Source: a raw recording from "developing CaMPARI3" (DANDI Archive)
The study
CaMPARI is a fluorescent calcium sensor that violet light converts permanently from green to red while calcium is high. It also dims reversibly on binding calcium. To develop CaMPARI3, the authors expressed CaMPARI1 and candidate variants in mice with viral vectors and compared them by two-photon imaging of living visual cortex.

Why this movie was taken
It is one of many recordings in that comparison, here of the earlier sensor CaMPARI1, delivered by local AAV injection (mouse C5, P60, sex not recorded). Primary visual cortex, 140 µm deep by the recording's name; 950 nm excitation. Whether stimuli were shown, or violet light given during this clip, is not stated. Left: fluorescence; active neurons should darken. Right: same area, dimming below each pixel's 85th percentile in noise units; white means dimmer. The clip runs 0 to 29.8 s, 150 frames about 0.2 s apart, each averaging 6 raw frames (30 per s), smoothed in time and space. It was chosen to include the clearest local dip in the authors' traces, so is not a random sample. No motion or bleaching correction; movement, bleaching, stray light or vessel shadows can also show on the right. Scale not recorded; the picture may be rotated or mirrored.

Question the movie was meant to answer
Does CaMPARI1 fluorescence change over time in this field, and if so where, when, and is it local or field-wide?

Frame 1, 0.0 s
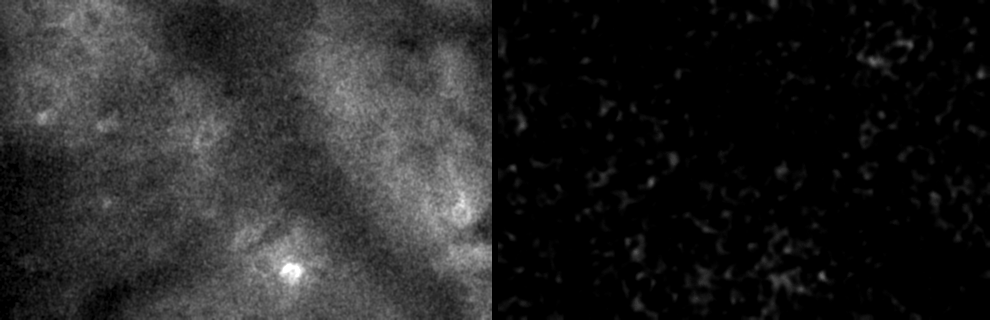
These are neurons and their neuropil in living mouse visual cortex, at a depth that usually falls in upper layer 2/3, filled with AAV-delivered CaMPARI1. When such a neuron fires, calcium enters through voltage-gated channels and binds the sensor's calmodulin, which grips its partner peptide and shifts the fluorophore toward a dimmer state. Pumps and exchangers then clear the calcium and brightness returns, so firing should appear as a transient local darkening. Permanent photoconversion also needs violet light, whose use here is not stated.

Most fluorescence is a diffuse haze, probably labelled dendrites and axons too fine to resolve. A few compact bright spots and faint ring-like profiles stand out from it, probably somata, with sensor sparse in the nucleus of the ringed ones. The brightest spot could be a heavily expressing or unhealthy cell, so its brightness alone does not mean low calcium. The broad dark bands crossing the tissue are probably blood vessels, or shadows of vessels above, which lack sensor and absorb light.

At the start, no cell shows convincing activation: the dimming map holds only weak, scattered specks without a soma-like shape, as expected from noise. The test is whether one cell dims alone or the whole field changes together.

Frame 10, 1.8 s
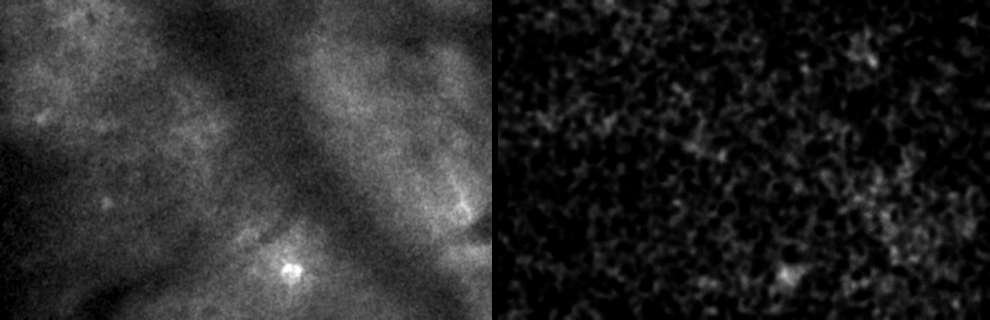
The labelled tissue dims almost everywhere at once: fluorescence starts to fall at about 1.0 s, and by 1.8 s it is down by about 4% across most of the tissue and by about 10% along the broad dark band. Such a spread is unlike one neuron firing. Synchronous calcium entry into dendrites and axons could dim the neuropil together, but so could more blood absorbing light above the plane; blood vessels near the surface dim calcium-insensitive GFP in mouse cortex too (PMC12119086). Tissue movement has less support, since the field hardly shifts sideways and the ringed cell at the right edge keeps its outline.

A small bright profile in the left-hand tissue loses more light than its surroundings while keeping its shape, and the brightest cell falls about 8% against 5% around it. Local calcium or a slight depth change could explain either. A compact spot in the upper right tissue stands out in timing: it dims from 0 to 1.2 s, before the wider change, and persists. The early speck there was therefore not simply noise.

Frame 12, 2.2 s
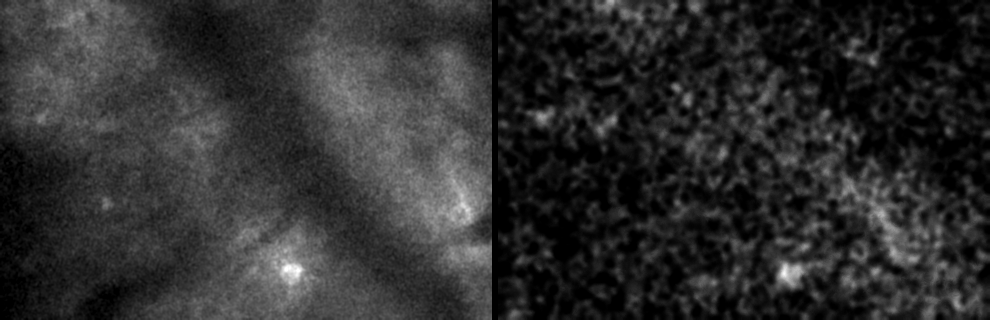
The dimming deepens over this 0.4 s and becomes organised around tissue structure, most clearly as a streak just inside the broad dark band, toward its better-labelled side. A vessel-shaped pattern points away from a single firing neuron. The band also measures about 7% wider at half depth than at the start, mainly because that margin moves outward, so a vessel may be widening, or its shadow deepening off centre. Arterioles elsewhere in cortex do dilate with local activity, but the vessel type is unknown here. A neuropil calcium rise is not excluded, though it has no obvious reason to follow a vessel.

The brightest cell continues to dim steadily, and two faint profiles in the left-hand tissue now strengthen too. These could be active cells, though small bright structures also lose most signal when focus drifts. Cell outlines barely change, so any movement is slight. The upper right candidate fades a little in the map as the wider dimming grows, which separates its timing from the field, but it remains too faint to call firing.

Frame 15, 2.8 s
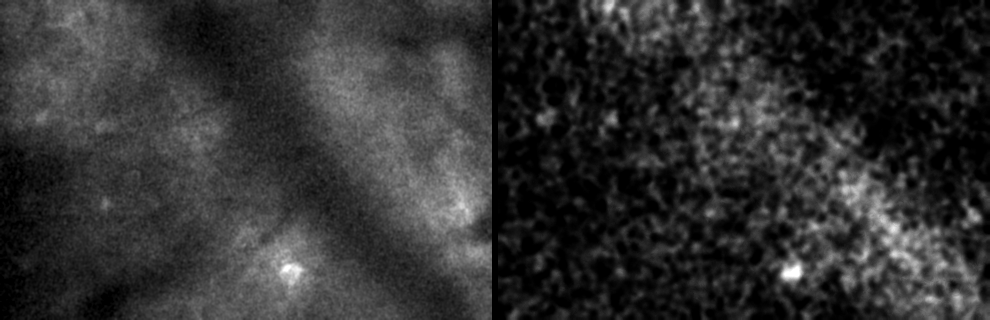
The dimming now stands out as a vessel-aligned band and a compact spot on the brightest cell, but it remains field-wide: most labelled tissue is still about 4 to 6% below its earlier brightness, while the band is down by 16 to 22%. The upper right spot also stays dim, although the map shows it less clearly. The streak broadens along the dark band and lies within it, where few labelled neurons contribute, and the band measures almost a tenth wider than at the start. That favours a vascular explanation, a widening vessel or more blood absorbing light above. The tissue shifts sideways by about a pixel, far too little to produce a fall this large on such smooth edges.

The brightest cell has lost about a fifth of its light above its surroundings, making it a better local calcium candidate than before. Yet its core dims unevenly, the lower half more than the upper, which leaves a crescent. Uniform sensor dimming would not readily produce that, although display clipping hides part of the fall in the brightest half. The right-edge cell keeps its ring and dims no more than the tissue beside it.

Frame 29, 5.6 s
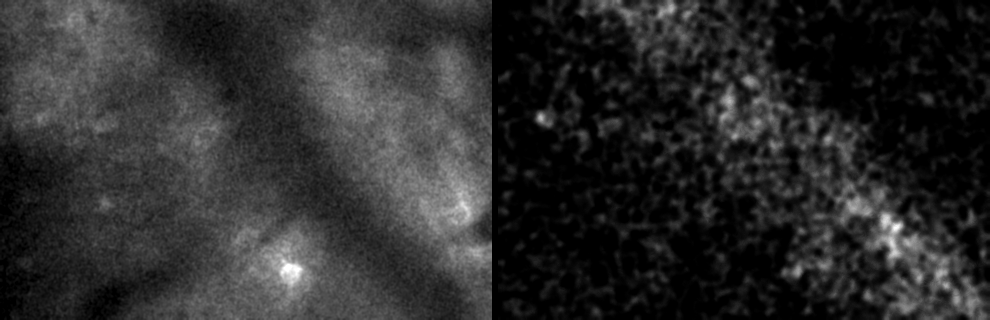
The brightest cell regains most of its fluorescence, while the vessel-aligned dimming outlasts it. The cell stays strongly dimmed until about 3.8 s, then recovers gradually and is nearly back by 5.6 s, when the band is still 12 to 22% down and only beginning to weaken. Their separate timing means the cell is not simply following the vessel-related change. A local dip with a seconds-long recovery would suit CaMPARI1, which releases calcium slowly (PMC6202339). However, the cell's core also refills from a crescent to a rounded shape, so a small focal return remains as plausible. The right-edge cell keeps its ring throughout, which limits how far focus could have moved.

A small spot in the left-hand tissue dims most at 4.6 to 5.2 s, losing more than half of its light above its surroundings before partly recovering. The pattern of loss matches the spot's own bright image, as calcium-bound sensor filling a small soma or process would, and its peak is later than the brightest cell's. Movement is not excluded, but this is now the clearer local candidate.

The band's persistence favours a slow vascular or absorption change over neuronal firing.

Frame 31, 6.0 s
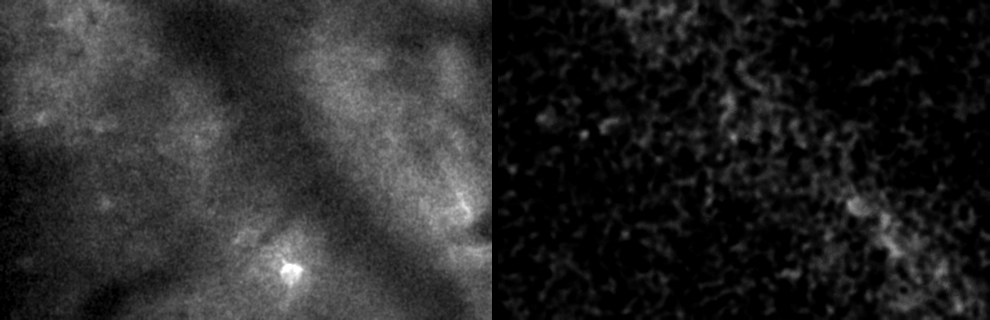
The tissue along the vessel band is now returning toward its brighter state: its dimming falls steadily through these 0.4 s, while the brightest cell has almost finished recovering. Because the whole length of the band fades together, one shared cause is likely, such as the vessel or its absorbing blood returning to its earlier state, or tissue settling back. The brightest cell keeps its rounded core and fine processes, probably proximal dendrites, so focus there is now fairly stable.

As the band fades, a compact rounded patch and a short streak remain within it. The patch declines more slowly than its surroundings and is roughly soma-shaped, so it could be a weakly labelled neuron with calcium still raised. But no matching cell body is visible in the fluorescence there, and a local vessel feature could leave the same residue. The left-hand spot also fades, while a small neighbour persists weakly; neither establishes firing.

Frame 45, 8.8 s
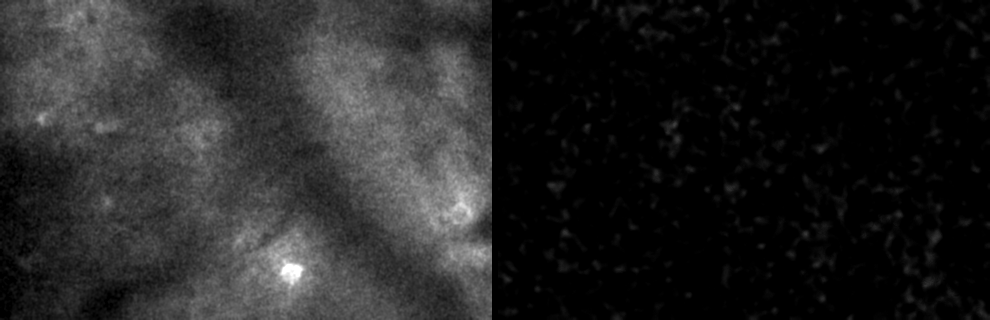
The tissue returns most of the way to its bright state: dimming along the vessel band falls away first, a diffuse remnant at its lower end lingers from 7.0 to 8.4 s, and by 8.8 s only a few percent remains along the band. This reversal argues against bleaching or permanent photoconversion as the main cause of the episode, since neither would restore fluorescence. A recovery lasting seconds and ending unevenly along the band suits a vessel or its blood settling back, and the band narrows again over the same period. Slow calcium clearance could take as long, but it would not explain the vessel alignment.

The compact patch in the band is gone by 6.4 s, so its suggested slow decline, and the case for a hidden active neuron there, are weakened.

The brightest cell stays bright with a full, rounded core, showing no second dip. The right-edge cell shows its ring together with a bright process above it, and the left-hand spot brightens back to a clear profile. The spot's return could be calcium leaving the sensor or a slight depth change. A small focal contribution to the brightest cell's earlier dip therefore remains possible.

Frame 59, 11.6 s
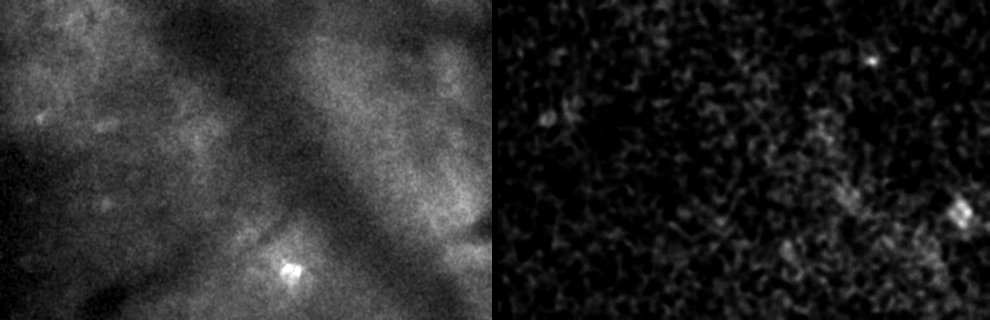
The labelled tissue, brightest from about 9.8 to 10.2 s, begins a second dimming episode. Fluorescence starts to slip from about 10.4 s; by 11.2 s weak dimming is scattered across the field, and by 11.6 s it strengthens, partly along the vessel band.

The right-edge cell now dims most, losing about half of its light above its surroundings between 10.4 and 11.6 s. Its dimming forms a small ring matching its bright outline, as expected if sensor in the cytoplasm around a nucleus bound calcium during firing. The ring grows faint but keeps its shape, the process above it fades too, and other ringed cells in the field keep their contrast. A general slip in depth would not readily spare those cells, so a calcium rise is the better explanation here, although a local tissue shift beside the dark gap at this cell's margin is not excluded.

The brightest cell contributes little this time, falling by less than a tenth, with slight notching of its core, so the two cells do not respond alike. The upper right spot reappears together with the right-edge cell. A small bright profile visible there at 10 s loses its light, so weak activity or a depth change in that profile fits better than a moving edge.

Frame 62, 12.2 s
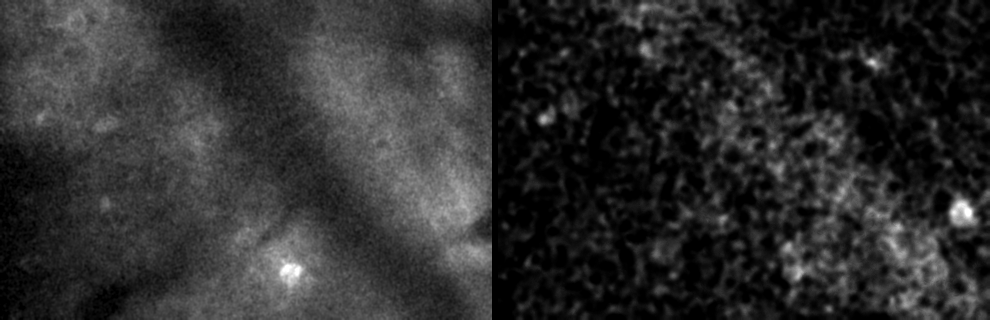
The tissue along the vessel band dims steadily over these 0.6 s, as weak patches join into a broad strip running the band's length and widening at its lower end. The band itself also measures wider than in the bright state at 10 s. This repeats the pattern of the first episode, so the same slow cause has probably recurred: a vessel changing calibre or blood content. Neuropil calcium could also rise repeatedly, but would not be expected to follow sparsely labelled vessel territory.

The right-edge cell stays the strongest dimming site and is dimmest at about 12.0 s, at roughly half of its earlier light above the surrounding tissue. It led the band, so it is not simply following it. Its ring is faint but still present, and the dimming follows the cell's own bright image, as calcium held high in a soma would produce. A small cell leaving focus would more readily change the outline's shape.

The brightest cell now joins weakly, dimming in uneven arcs while its core stays slightly notched, which could be slight displacement. The upper right spot remains dim, about 15% below its level at 10 s, and looks weaker only as the surrounding map fills in.

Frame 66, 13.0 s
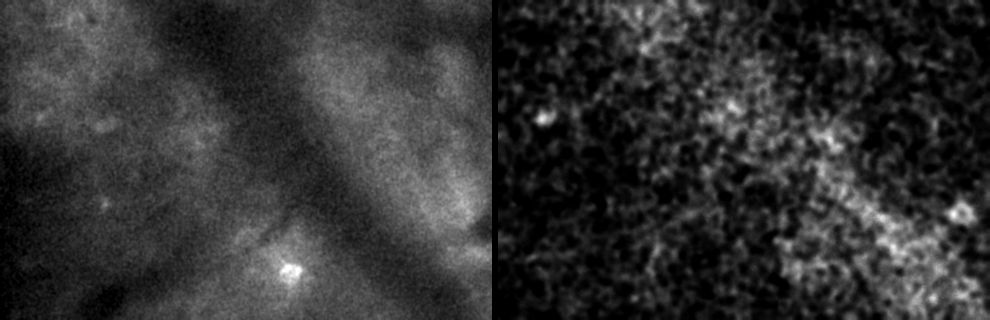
The right-edge cell starts to recover while tissue along the vessel band keeps dimming, so the two have different time courses. The cell is dimmest near 12.0 s and has regained a small part of its lost light by 13.0 s, its dimming again forming a small ring. Calcium leaving the cytoplasm around a nucleus would fit this shape, and a slow return suits CaMPARI1's slow calcium release (PMC6202339). Its outline is still faint and the brightest cell's core is unevenly filled, so a slight focal contribution remains possible.

The vessel-related dimming sharpens into a streak inside the band, on the side facing the brighter labelled tissue, where fluorescence is now about 20% below its bright level. It also strengthens toward the opposite margin near the band's upper end. The band measures about a tenth wider at half depth than when brightest at 10 s. This fits widening or greater blood absorption better than a simple sideways slide, though deepening of an off-centre shadow would look similar.

The left-hand spot dims further and stays compact, as a small active cell or process would. The upper right spot stays dim too, although it blends into the filled-in map.

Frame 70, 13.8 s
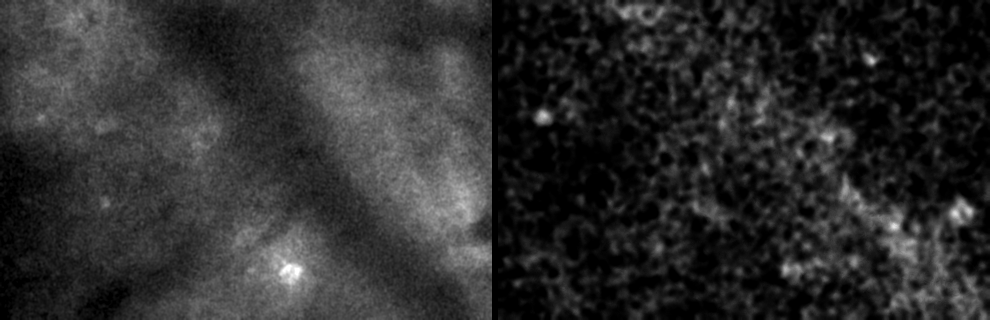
The tissue along the vessel band starts brightening again after about 13.2 s, but by 13.8 s only about a fifth of its dimming has reversed and fluorescence there is still 13 to 19% below its bright level. The map fades more sharply than the tissue itself. The broad, simultaneous easing suggests one shared cause reversing, probably vessel calibre or blood content. A thin streak and a compact spot inside the band outlast the rest, much like the residue of the first episode, so they more likely mark a vessel feature than a hidden active neuron.

The right-edge cell and the left-hand spot do not follow this easing. The cell's recovery pauses with over a third of its light above the surroundings still missing, and the left-hand spot reaches its lowest level at about 13.6 s, with about half of its light gone. Prolonged calcium elevation, or small profiles still out of focus, could explain both; the loss follows each profile's own bright image, which favours calcium.

The brightest cell keeps only a small dim patch at its core. The upper right spot is clear again as the surrounding dimming thins, having stayed dim throughout this episode, so weak lasting activity or a lasting depth change fits better than a brief crossing of one position.

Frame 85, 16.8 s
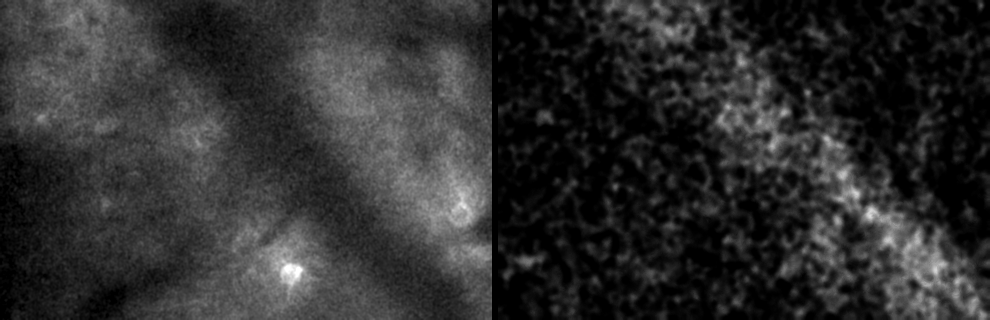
The tissue along the vessel band recovers only in part, to about 11 to 15% below its bright level near 14.4 s, then slowly dims again, reaching about 20% in the streak by 16.8 s along most of the band's length. Labelled tissue elsewhere stays about 4 to 5% down throughout. The second and third dimmings are therefore two deepenings of one sustained episode. The renewed deepening brings no clear new cell response: the brightest cell stays slightly dim with a mostly rounded core, and the right-edge cell brightens as the band dims. The band can change without these cells slipping out of focus, which weakens a shared movement explanation. It also widens slightly again. A slow change in vessel calibre or absorbing blood, as in spontaneous vasomotion near 0.1 Hz known elsewhere (PMC11023696), fits better.

The right-edge cell recovers gradually and is almost back by 16.0 s, its ring brightening in place. That seconds-long return of the whole outline is what slow calcium release would give, though refocusing is not excluded. The left-hand spot recovers only partly, and another small profile below it fades, possibly through slight depth movement separate from the vessel change.

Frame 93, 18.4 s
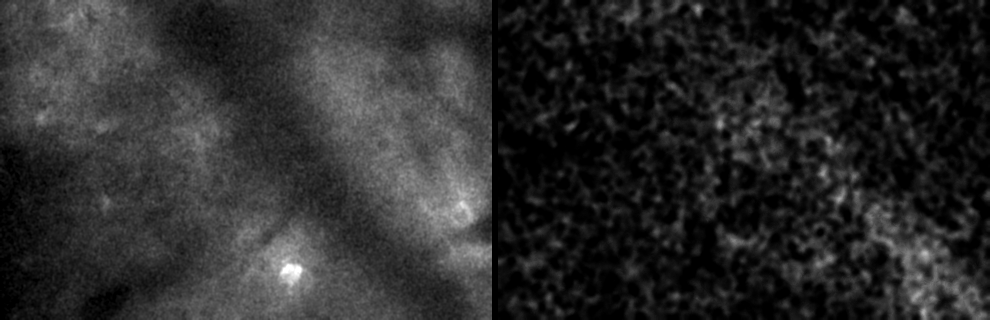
The tissue along the vessel band reaches the bottom of its third dimming at about 17.4 s and begins to brighten after 17.6 s. By 18.4 s about a third of the loss in the upper band and streak has reversed, but much less at the lower end, and the band is still 11 to 17% down. That uneven recovery repeats the first episode, so the same structure, probably the vessel or its absorbing blood, is likely responsible again. About 4 s separate this trough from the second, against roughly 9 s between the first two, so any vasomotion here is irregular rather than a steady rhythm.

A compact spot inside the band is strongest from 17.4 to 17.8 s and gone by 18.2 s. No cell body is visible there, so a local vessel feature is likelier than a firing neuron.

The brightest cell dims weakly with the band, as a compact patch from about 17.2 to 18.0 s, and eases by 18.4 s while its core looks notched. A small calcium rise, slight tissue movement or the same absorption change could do this. The right-edge cell dims weakly at 17.6 to 18.0 s but keeps its ring, far less than in its earlier dip, so it gives no clear sign of firing.

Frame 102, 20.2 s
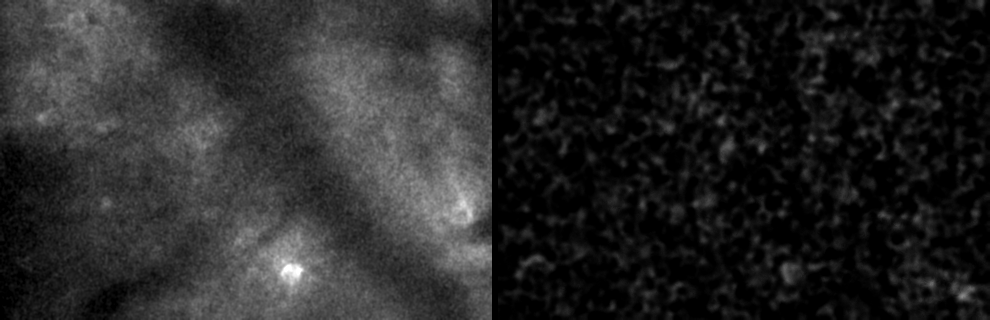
The tissue along the vessel band pauses in its recovery from about 18.6 to 19.6 s, still some 10 to 16% below its bright level, then brightens again. The upper length leads while the lower end stays dim until about 19.6 s, and by 20.2 s the band is within about 7 to 10% of its bright level. The stepwise, uneven return suits a slow change in the vessel or its absorbing blood, and the band narrows as it brightens.

A ring-shaped patch appears within the band's lower half at 18.8 to 19.2 s, then breaks up. Calcium in cytoplasm around a nucleus could look like this, but no labelled cell is visible there, so a vessel-related change or noise remains likelier.

The brightest cell dims weakly as the band clears, first as a crescent at 19.6 s, then as a compact patch at 20.0 s that is slightly weaker by 20.2 s. This timing separates it from the band and allows a small calcium rise. Its core is still unevenly shaped, however, so slight displacement explains the crescent at least as well. The right-edge cell keeps its ring without clear dimming.

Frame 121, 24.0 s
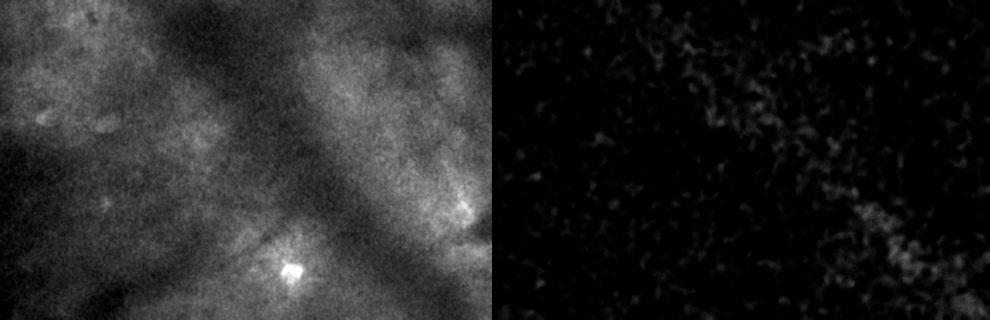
The tissue along the vessel band reaches a bright state by 22.8 s, after a weak, patchy dimming at about 21.4 s, then starts a fourth dimming between 23.4 and 24.0 s. It dims along most of the band's length, by about 6 to 12%, with the streak inside the band among the strongest parts, while the rest of the tissue falls by only about 1%. Recurrence in this vessel-shaped region again favours changing calibre or absorbing blood over neuronal firing. The band narrows as it brightens and widens slightly as it dims, though a deepening shadow could look similar.

The brightest cell loses its weak dim patch by 20.8 s, and its notched core fills out as the tissue brightens. Brief calcium entry could end this way, but the changing shape favours refocusing. It stays bright as the band dims again, so the two remain separable.

The right-edge cell keeps its ring without clear dimming. The upper right spot dims between about 21.4 and 22.2 s while the rest of the field is still brightening, and lasts to 22.8 s. That opposite timing makes it a genuinely local change: weak activity in a small labelled profile, or a slight depth change there.

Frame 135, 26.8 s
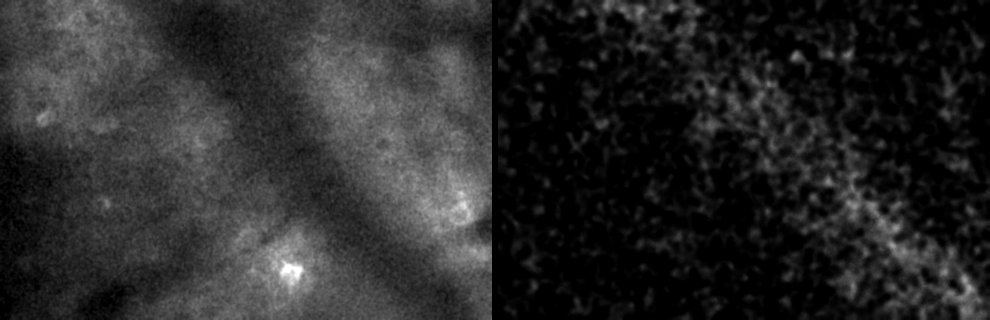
The tissue along the vessel band ends its fourth dimming quickly, nearly clear by 25.0 s, then begins a fifth. Weak dimming is scattered across the field at 25.8 s before it concentrates along the band by 26.4 s and is still strengthening at 26.8 s, when the band is down by 10 to 15% and the rest of the tissue by about 3%. The fourth episode was therefore brief and weak, and the irregular spacing again argues against a steady vasomotion rhythm. The dimming covers much of the band's width, with a stronger streak toward the well-labelled side, and the band widens by about 4%, as a dilating vessel or extra absorbing blood could produce.

The right-edge cell keeps its ring as the band dims, so large focal drift is an unlikely cause. The brightest cell dims slightly with the band as its core becomes more notched, which a small movement or absorption change could explain as well as calcium. Neither cell shows firing. The scattered onset could be a field-wide absorption change, slight movement or weak neuropil calcium. The upper right spot does not dim beyond its surroundings this time; weak specks appear a short way from it instead.

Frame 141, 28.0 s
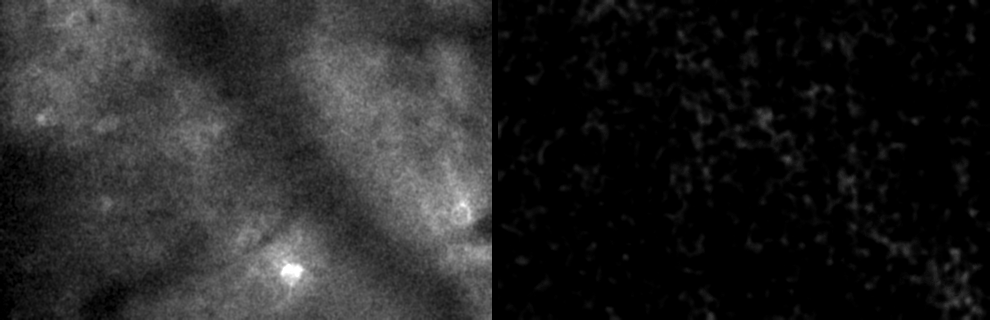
The tissue along the vessel band reaches its fifth dimming trough at about 27.0 to 27.2 s, then recovers quickly from 27.4 s and is within about 3 to 7% of its bright level by 28.0 s. The well-labelled tissue beside the band clears first, while thin remnants persist inside the band and at the lower end, the region that lingered before. This repeated order again points to one structure, probably the vessel or its absorbing blood. More than half of the loss reverses within a second, which is fast for a calibre change, so altered blood content or slight tissue movement may contribute; the tissue does shift sideways by most of a pixel as it recovers.

The brightest cell's notched core fills out as the band clears, and its slight dimming reverses with it, so movement or shared absorption explains it at least as well as calcium. The right-edge cell keeps its ring, limiting how large any shift could be, and shows no clear calcium dip. The specks seen in the upper right tissue fade from about 27.4 s as the band recovers, so here they could simply share the wider change.

